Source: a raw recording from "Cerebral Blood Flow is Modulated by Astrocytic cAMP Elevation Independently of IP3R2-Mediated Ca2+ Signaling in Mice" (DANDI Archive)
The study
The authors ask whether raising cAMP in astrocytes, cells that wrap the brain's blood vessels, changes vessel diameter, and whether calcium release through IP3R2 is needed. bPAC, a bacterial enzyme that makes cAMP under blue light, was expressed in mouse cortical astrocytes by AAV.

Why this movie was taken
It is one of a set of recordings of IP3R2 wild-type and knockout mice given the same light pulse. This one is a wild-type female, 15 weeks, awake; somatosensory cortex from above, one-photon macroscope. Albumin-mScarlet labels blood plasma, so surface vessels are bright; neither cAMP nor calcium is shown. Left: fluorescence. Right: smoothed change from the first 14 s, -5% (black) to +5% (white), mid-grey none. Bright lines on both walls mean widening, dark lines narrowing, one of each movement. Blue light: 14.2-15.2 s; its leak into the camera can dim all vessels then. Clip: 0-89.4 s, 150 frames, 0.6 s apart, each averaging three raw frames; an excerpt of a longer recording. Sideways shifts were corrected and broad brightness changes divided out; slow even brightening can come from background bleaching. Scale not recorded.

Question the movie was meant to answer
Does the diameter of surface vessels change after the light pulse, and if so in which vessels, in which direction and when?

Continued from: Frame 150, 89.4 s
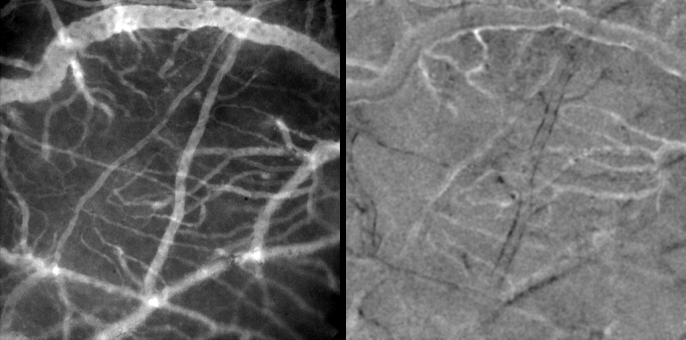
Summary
Surface arteries set their calibre through smooth-muscle tone and feed the cortex; veins drain it and mostly follow pressure. Before the light, the central artery narrowed by about 6-7% (7.2-10.2 s), then dilated by about 13% with its side branches, crossing, left-edge and lower-right arteries (12.0-13.8 s). It was near resting calibre by 16.2 s. It kept cycling afterwards, about every 5 s, with brief smaller widenings near 17.4, 24.6, 31.8-32.4, 42.0, 47.4, 52.2, 55.8, 70.8-71.4, 76.2 and 87.0 s and narrowings between them, ending narrowed on both walls at 89.4 s. This pace lies within the vasomotion range of awake mouse cortex, 0.05-0.25 Hz [PMC12361817]; arousal or pressure may contribute.

The long diagonal vessel changed more slowly. It narrowed from the time of the light, by about 10% at 16-25 s, regained its resting width near 26.5 s, then widened, to about 16% at 42.6 and 69.0 s, with troughs at 54.0, 58.8, 73.2 and 78.6 s. The probable venous trunk showed no clear widening. Fine branches flickered as blood of changing plasma content drained.

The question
Diameters change after the pulse, but this movie only partly answers whether the light changes them. The arterial family shows no sustained shared dilation: its swings after light are smaller than the one at 12.0-13.8 s, and its walls are narrowed at 89.4 s. That pre-light dilation also raises its reference, so later narrowing may be overstated and small widening hidden. The best candidate is the diagonal vessel: narrow at 16.2 s and for about 10 s, then bright on both walls at 43.2 and 57.0 s. A thin tributary and some draining mid-field branches darken and then brighten over the same periods, so the slow change is not confined to it. Its narrowing begins within 1-2 s of the light, its widening about 12 s after, but it is one trial after a 14 s baseline, in a vessel of uncertain type. Leak affects 14.4 s. Light alone can dilate arterioles in mice without light-sensitive proteins [PMC5290324], so without no-bPAC or no-light controls cAMP cannot be credited; without knockouts, IP3R2 is untested.

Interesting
1. The diagonal vessel often keeps its widening while the arteries narrow (43.2, 57.0 s), and follows their fast cycle only weakly, about 0.6 s late. Blood-flow oscillations pass from arteries to veins with a short delay and are weakest in veins [PMC12361817], so a slowly filling vein is a good guess; an artery with separate tone or a local cAMP responder is not excluded. That it differs is fairly certain; the cause is not. Flow direction, smooth-muscle labelling and repeated pulses with long baselines and no-bPAC controls would test this.

2. Thin arterial branches change slightly before the central artery, by roughly 0.3 s on average through many cycles; near 56.4 s the crossing vessel and upper side branch darken while it is still pale. Tone may change first in small branches and spread upstream, as in stimulus-evoked dilation [PMC7481125], or red-cell content may shift their signal. Confidence is moderate, because the lead is shorter than one frame. Faster diameter imaging with pupil, movement and heartbeat records would separate these explanations.

3. Mid-field branches brighten and darken across their width, and dark and bright streams run side by side in the hooked vessel (46.8-48.6 s). This suggests tributaries deliver blood of different red-cell content that mixes poorly. Confidence is moderate. Labelled red cells imaged together with plasma would test it.

